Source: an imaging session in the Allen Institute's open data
# After the water: silence, then a trade-off between cells in mouse motor cortex

In this session one neuron in a mouse's motor cortex was wired to a water port, so that its firing brought the port within reach. The circuit's most orderly activity came after that job was done. Each reward silenced most of the recorded cells for about two seconds. Often a group of five cells then lit up as the licking ended, some four seconds after the water. On about a third of rewards another cell fired hard during drinking, and the harder it fired, the darker those five stayed.

The wired neuron largely escaped the silence. Its firing tended to outlast the trials it won, so most of its bursts fell between trials, when they earned nothing and could only delay the next drink.

## The circuit and the task

The cells lie 125 micrometres below the surface of primary motor cortex, in upper layer 2/3. Excitatory neurons in this layer combine input from sensory cortex, thalamus and one another, and pass it to the deeper neurons that command movement. In this adult male mouse they made GCaMP6s, a protein that brightens when firing lets calcium into a cell. Activity is given here as the percentage rise above a cell's baseline brightness. A "burst" is a rise of at least 50% within half a second, with a higher bar for noisy cells.

The experimenter picked 23 cells, which were imaged about 19 times a second through four minutes of rest and 24 minutes of task. One of them, the conditioned neuron, controlled the port. Each trial began with the port withdrawing, followed 0.18 s later by a tone. Whenever the neuron was more than about a third brighter than baseline, the port stepped forward, and it moved faster the brighter the cell. If it covered 6 mm within ten seconds, a lick released water. A pause of several seconds followed every trial, and the next could not start until the neuron had been quiet for half a second. The mouse succeeded on 62 of 95 completed trials. It collected water promptly from the first trial, so the routine was probably familiar, but its training history is not recorded.

In published work on this task, conditioned neurons typically grow more active within about 40 trials while most neighbours change little (Daie and colleagues, 2026, preprint). Measurements below come from this one session unless another source is named.

## The conditioned neuron fired most when it could earn nothing

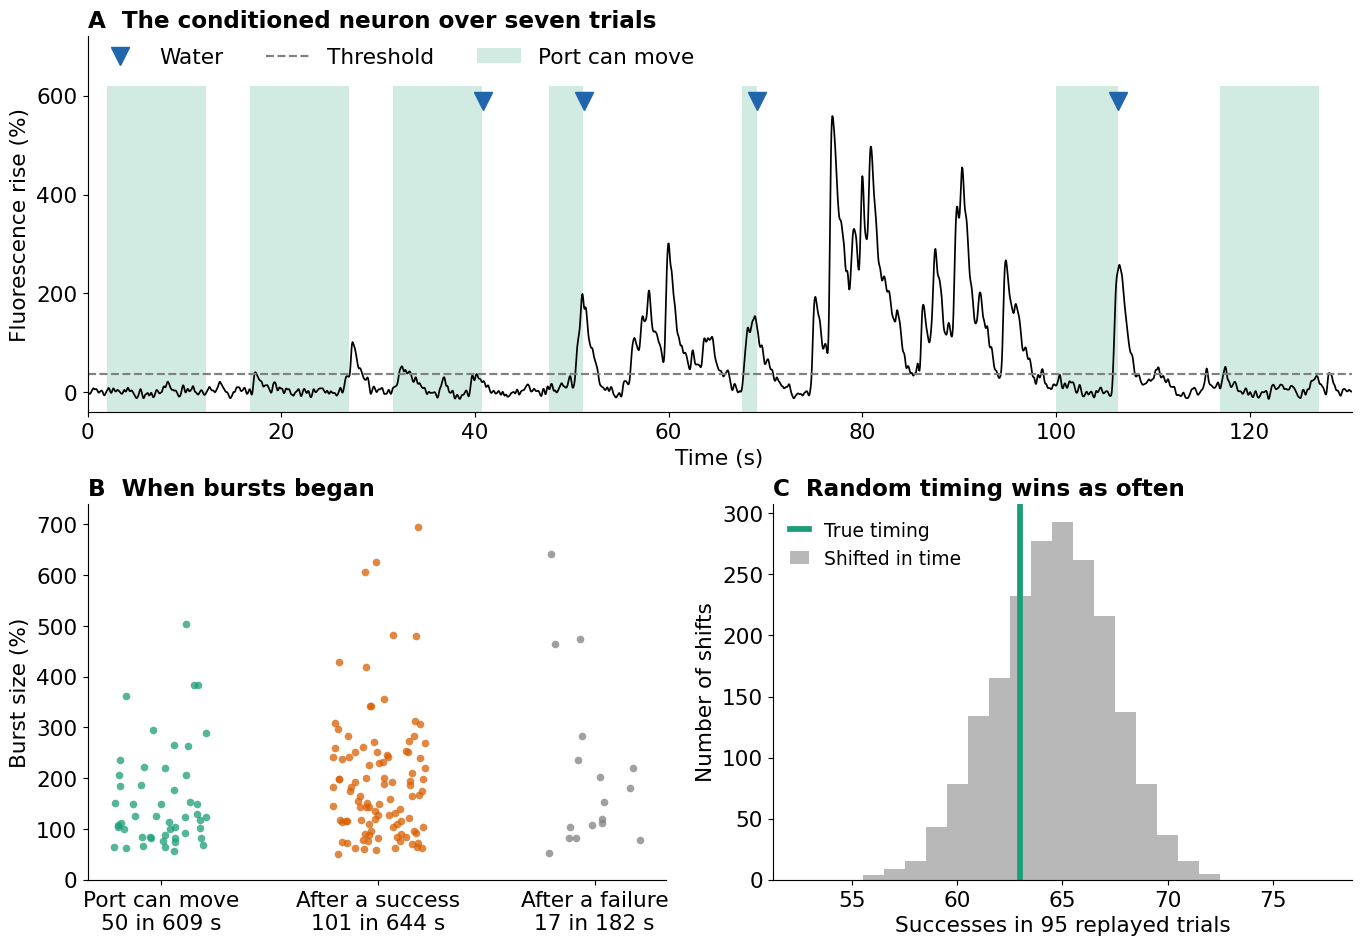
The conditioned neuron produced 168 bursts. Of these, 118 (70%) began between trials, which took up 58% of the time. So did 16 of its 20 largest. It burst 4.9 times a minute while the port could move, 5.6 times a minute after failures and 9.4 times a minute after successes (panels A and B). Because each new trial had to wait for quiet, the neuron held up the task for 245 s, or 17% of the session. The longest single wait was 27 s.

The rules are enough to produce this imbalance, since a good burst ends a trial and further bursts prolong the pause. The same rules, started at arbitrary moments in the neuron's activity, put 72% of bursts between trials. Even its resting activity, with no water at all, gives 64%. The neuron also fired in runs. It burst 8.8 times a minute between 1 and 5.5 s after water, but about 12 times a minute in the same interval after any of its own bursts.

Its timing brought no measurable gain in successes. Replaying its recorded activity through a model of the port reproduces 93% of trial outcomes and yields 63 successes. The same activity, shifted to arbitrary times, yields 65, with a 95% range of 59 to 70 (panel C). Its activity from the rest period would have won only 42% of trials, or 46% allowing for a dimmer baseline then. That resembles the poorest four minutes of the task (44%), so it only hints that the task roused the neuron. Fourteen successes involved no burst at all. On these, small signals and measurement noise were enough to nudge the port home.

The surplus firing probably persists because the inputs which drive this cell do not switch off when the port arrives, and because the only penalty is an unsignalled delay. Daie and colleagues also found that activity after reward lengthened the pauses as mice learned.

## It had two favoured moments in a trial

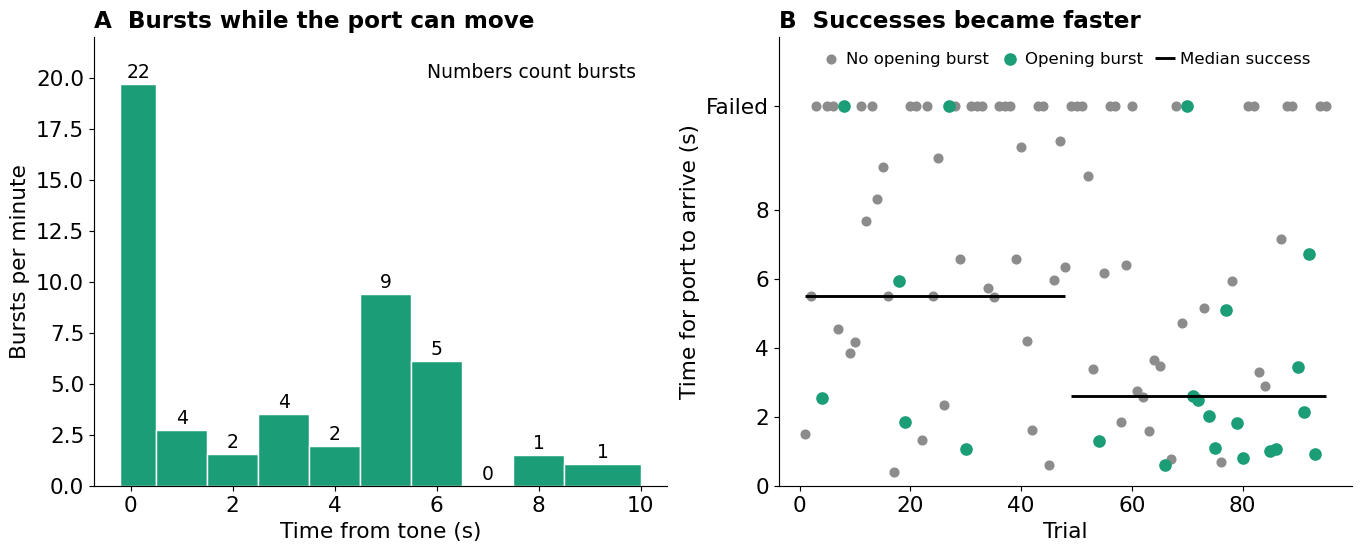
Although its timing won no extra trials, the neuron was far from random (panel A). On 22 trials it gave an opening burst, starting between the port's withdrawal and half a second after the tone. That is a rate of about 20 a minute. It then dropped to 2.4 a minute for almost four seconds. Between 4.25 and 6.25 s after the tone it recovered to 8.2 a minute, and afterwards it fell to 0.8. The second peak rests on only 15 bursts, but so tight a cluster is unlikely by chance wherever in the trial it might have fallen (p = 0.002). No programmed event occurs at that time.

Opening bursts typically became visible 0.3 s after the port started to withdraw and 0.1 s after the tone, so either could be the trigger. They tended to be commoner after a success, when the port had its full distance to retreat: 19 of 62 such trials had one, against 3 of 32 after a failure, though the gap depends on how bursts are counted. Sound, touch or a startled movement could each supply the input, and lingering arousal from the reward might help.

The second peak has no obvious source. My guess is that the mouse reacts to the start of a trial, settles, and makes a fresh movement about five seconds later if no water has come.

## Successes became faster, late and modestly

Trials with an opening burst succeeded 19 times out of 22, and the port arrived in a median of 1.8 s, against 4.7 s for other successes. The neuron gave 6 opening bursts in the first half of the trials and 16 in the second (p = 0.03). Over the same halves, the median time to success fell from 5.5 to 2.6 s (p = 0.02; panel B above). The best run was trials 61 to 80, with 18 successes, well after the point at which the published sessions had already improved. The mouse also reached for the port earlier. Its tongue made contact before the port had fully arrived on 9 of the first 20 successes and 17 of the last 20.

Several results argue for caution. The success rate rose only from 60% to 70% (p = 0.39), and it fell back to 9 of the last 15 trials. The neuron's mean activity rose from 44% to 63%, but that is within its own slow fluctuations. Its average response at trial start showed no reliable trend. Rewards per minute barely changed, from 2.5 to 2.7, as a few long waits used up much of the time saved.

The neuron's baseline brightness, like that of its neighbours, also crept up by about 5%, which by itself helps to move the port. With that creep removed, replayed successes in the second half take 2.6 to 3.1 s instead of 2.3 s. That is still well short of the first half's 5.4 s, but the difference is no longer statistically reliable (p > 0.1). An existing input at trial start may have become more effective, but one session cannot separate synaptic change from drift or a change in the animal's effort.

## Drinking silenced most of the circuit

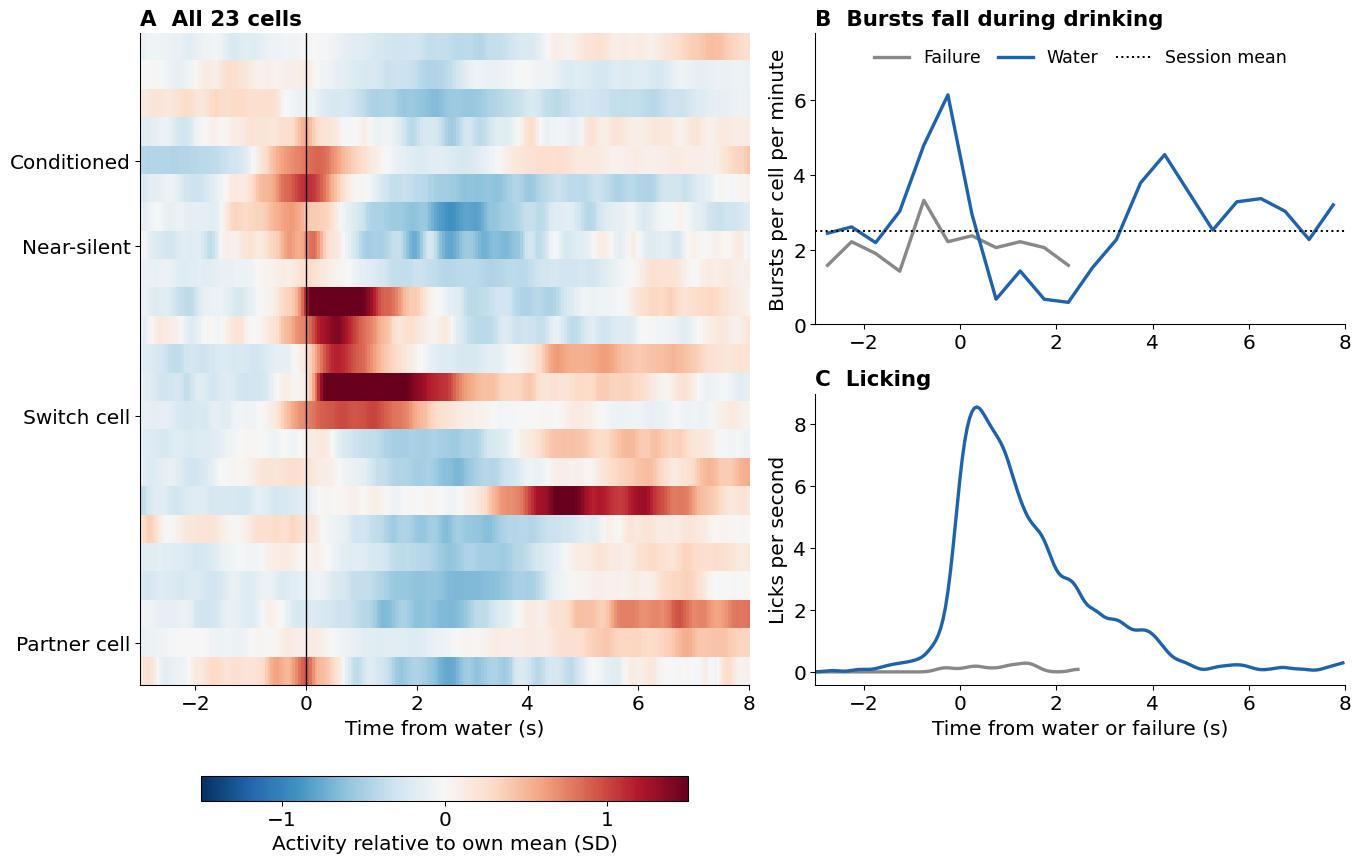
Around each reward the cells followed a repeatable order. Panel A ranks them by their peak times on half of the rewards and shows their activity on the other half. Some rose as the port approached. Five "water cells" peaked within about a second after the water, during licking at seven to eight licks a second. Then the population went quiet.

From 0.5 to 2.5 s after water, the 23 cells together began 41 bursts, where their ordinary rates predict 120 (p < 0.001; panel B). Three cells supplied 29 of those 41: the conditioned neuron, and the switch cell and partner cell described below. The remaining 20 cells managed 12 bursts between them over all 62 rewards.

Fluorescence lags firing and reached its low point about 2.6 s after water. Between 2 and 3.5 s, 15 of the 23 cells were significantly below their own averages, and only two were above. The 15 fell from a usual level of 26% to 5%. Their level at rest was 27%, so drinking left them much quieter than doing nothing. The group dipped on every one of the 62 rewards.

The end of a trial was not enough to cause this. After failures the same 15 cells began 41 bursts in two seconds where 39 were expected, whereas after water they began 7 where 73 were expected. About four-fifths of the dip remains after allowing for measured brain movement. Background glow from surrounding axons and dendrites probably supplies much of the dimming, since even an almost silent cell fell from 16% to 3%, but that cannot explain the loss of large, distinct bursts.

The protocol also scheduled a blue-light period after every trial. The cells dimmed abruptly by about 4% at its onset and brightened at its end, so some device was switching. The records do not say whether light reached the brain, or whether a virus injected two months earlier had made any cells light-sensitive. However, the period began more than two seconds after water, when the silence was already established, and it followed failures too.

Two mechanisms are plausible. The mouse may hold its body still to drink, which would withdraw movement-related input from these cells. Alternatively, reward may recruit local inhibition, since inhibitory neurons in motor cortex are known to respond to rewards (Lee and colleagues, 2022). Four short bouts of unrewarded licking produced no dip. That hints that tongue movement alone is insufficient, though four is too few to be sure.

## One cell foretold how the silence would end

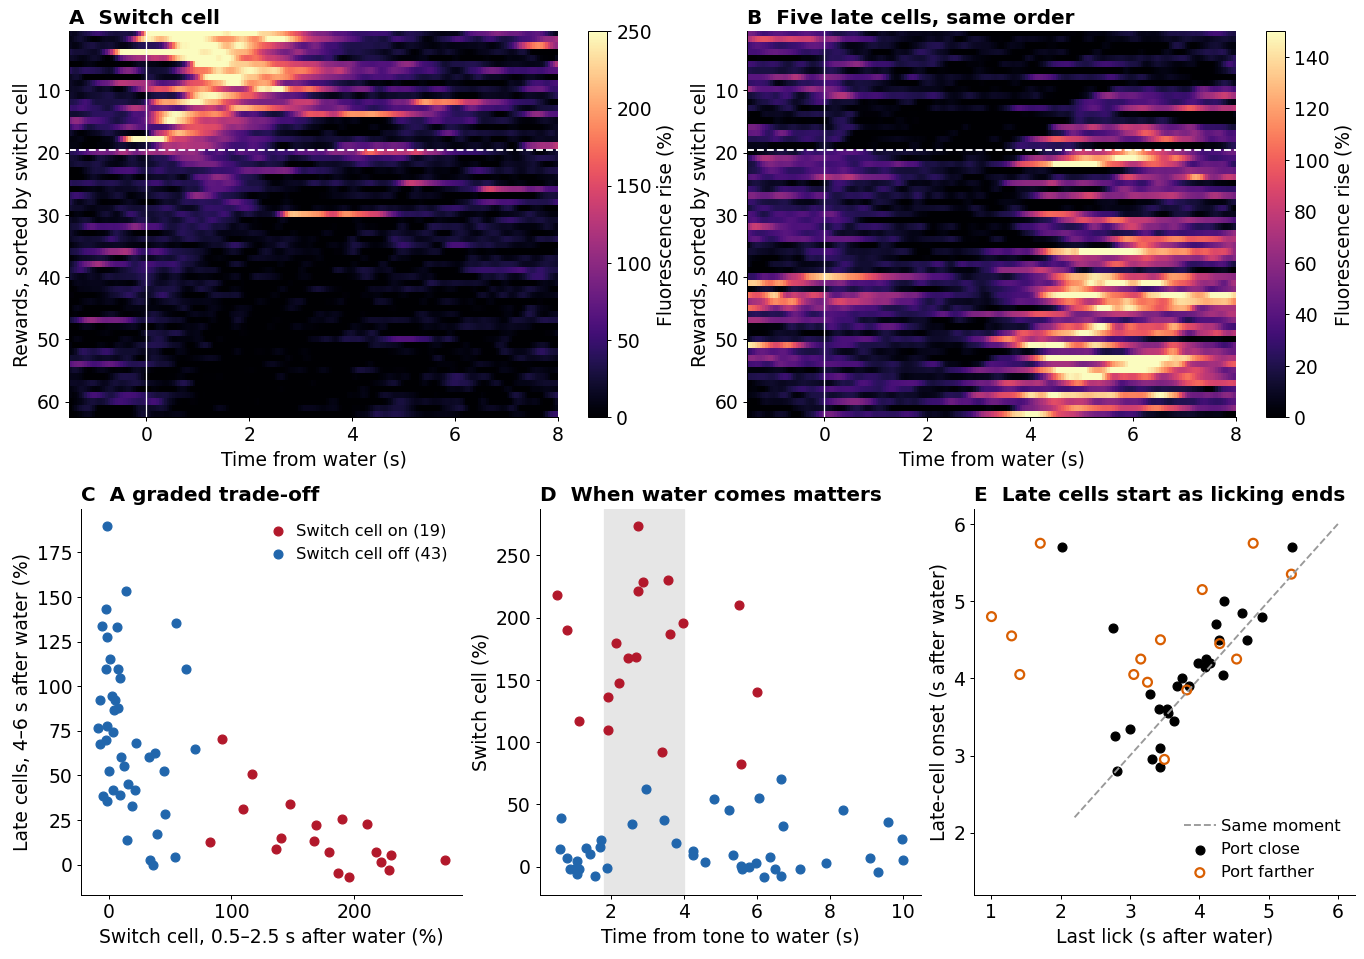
Five "late cells" came out of the silence strongly. They typically switched on 4.1 s after water, with the middle half of onsets between 3.6 and 4.5 s. Their onset marked the end of the drink (panel E). It fell within half a second of the last lick on 27 of the 43 rewards with a clear onset, against 13 expected by chance (p < 0.001). With the port close, where licks are least likely to miss it, the count was 23 of 28. The onset was unrelated to the end of the light period. The strongest late cell averaged 107% after successes and 6% at the matching point after failures.

The late cells did not follow every reward, and another neuron showed seconds beforehand when they would fail. I call it the switch cell, as a label and without implying that it causes the change. On 19 of 62 rewards it fired hard during drinking, averaging 174%. On the other 43 it averaged 16% (panel A). When it was off, the late cells reached 75% between 4 and 6 s after water. When it was on, they reached only 18% (panels B and C). They passed 50% on 30 of the 43 "off" rewards and on 2 of the 19 "on" rewards.

The rank correlation between the two was −0.70. It was equally strong in each half of the session, and it held (−0.70 and −0.75) when the late cells were chosen on one set of rewards and tested on the rest. The trade-off was graded: even among the "on" rewards, stronger firing meant weaker late cells (−0.65). "On" and "off" rewards were intermixed, so slow drift does not explain them. The silence in between was equally deep in both, and the next trial succeeded about equally often.

The switch cell was curiously selective about when the water came (panel D). It fired on 13 of 18 rewards delivered 1.8 to 4 s after the tone, but on only 6 of 44 earlier or later ones (p = 0.002, allowing for the search across cells and time windows). Elapsed time alone did not drive it. On 45 trials in which water had not yet come, it was active at the corresponding moment only once.

Behaviour differed too. The tongue touched the port a median of 14 times when the switch cell fired and 19 times when it did not. The port sometimes stopped about 0.7 mm short of its nearest position, which itself reduced the contacts, and the cell fired on 13 of those 29 rewards, against 6 of 33 with a closer port. Distance and timing were entangled, so either could contribute. However, the opposition between the switch cell and the late cells survived allowing for lick count, port position and trial number (−0.61).

My guess is that the two extremes are two ways of drinking. Water that arrives while the mouse is still moving after the start of the trial, or at an awkward distance, may be taken in a different posture. The switch cell would belong to that posture, and the late cells to a movement that closes an ordinary, longer drink. Movement-related activity is known to be widespread in the mouse brain and strongest in motor regions (Wang and colleagues, 2025). Direct inhibition is a poorer explanation, because the switch cell is presumably excitatory and peaks three seconds before the late cells begin. Whatever the cause, the same measure of water could be followed by very different patterns of cortical activity.

## Steady cells, resting cells and a partner

Twelve cells brightened at the start of a trial and two dimmed. Much of that brightening may be background. The almost silent cell, with just two bursts in the whole task, still rose by 21%, presumably reporting the tissue around it. Only three cells clearly exceeded this on average, with rises of 35% to 56%, and the conditioned neuron was one of them. The other two faded at different speeds. On failed trials, one was back at its starting level within three to four seconds, while the other was still elevated at seven.

Over the 24 minutes there was little adaptation. No cell's response to trial start changed reliably. Neither did the responses of the four dependable water cells, nor the depth of the silence. Lee and colleagues saw reward responses in excitatory motor cortex neurons fade over days of conditioning, and no such fading was detectable on this shorter scale.

The task may have changed which cells were active. Three of the water cells and two of the late cells were more active in every four-minute stretch of the task than at rest. One cell did the reverse, falling from 7.8 bursts a minute at rest to 2.4 in the task. This fits cells that are tied to actions which occur only when there is water to drink, although some stretches of the task stood out from the others in as many cells.

One of the liveliest cells, bursting 4.7 times a minute with rises of up to 940%, kept company with the conditioned neuron. Of that neuron's 168 bursts, 35 began within half a second of one of this partner's bursts, against 13 expected by chance. Their overall correlation was only 0.22, so they are distinct cells. The partner had no immediate response to water, but it followed the trials much as the conditioned neuron did. It jumped by more than 100% at the start of 13 trials, where chance predicts 5 (p = 0.002). It then fell quiet, averaging 19% from 1.5 s after the tone until the trial ended, against 67% between trials. A shared input, perhaps from movements made at trial start and during the pauses, could drive both cells.

## How far this reaches

These are 23 hand-picked, mostly active cells in one mouse, so their proportions are not a census of the layer. Licks were the only available measure of the animal's behaviour, which leaves posture, whisking and arousal as open explanations throughout. The silence during drinking and the opposition between the switch cell and the late cells are the firmest results. The five-second peak and the late improvement rest on few events and need repeating in other sessions.

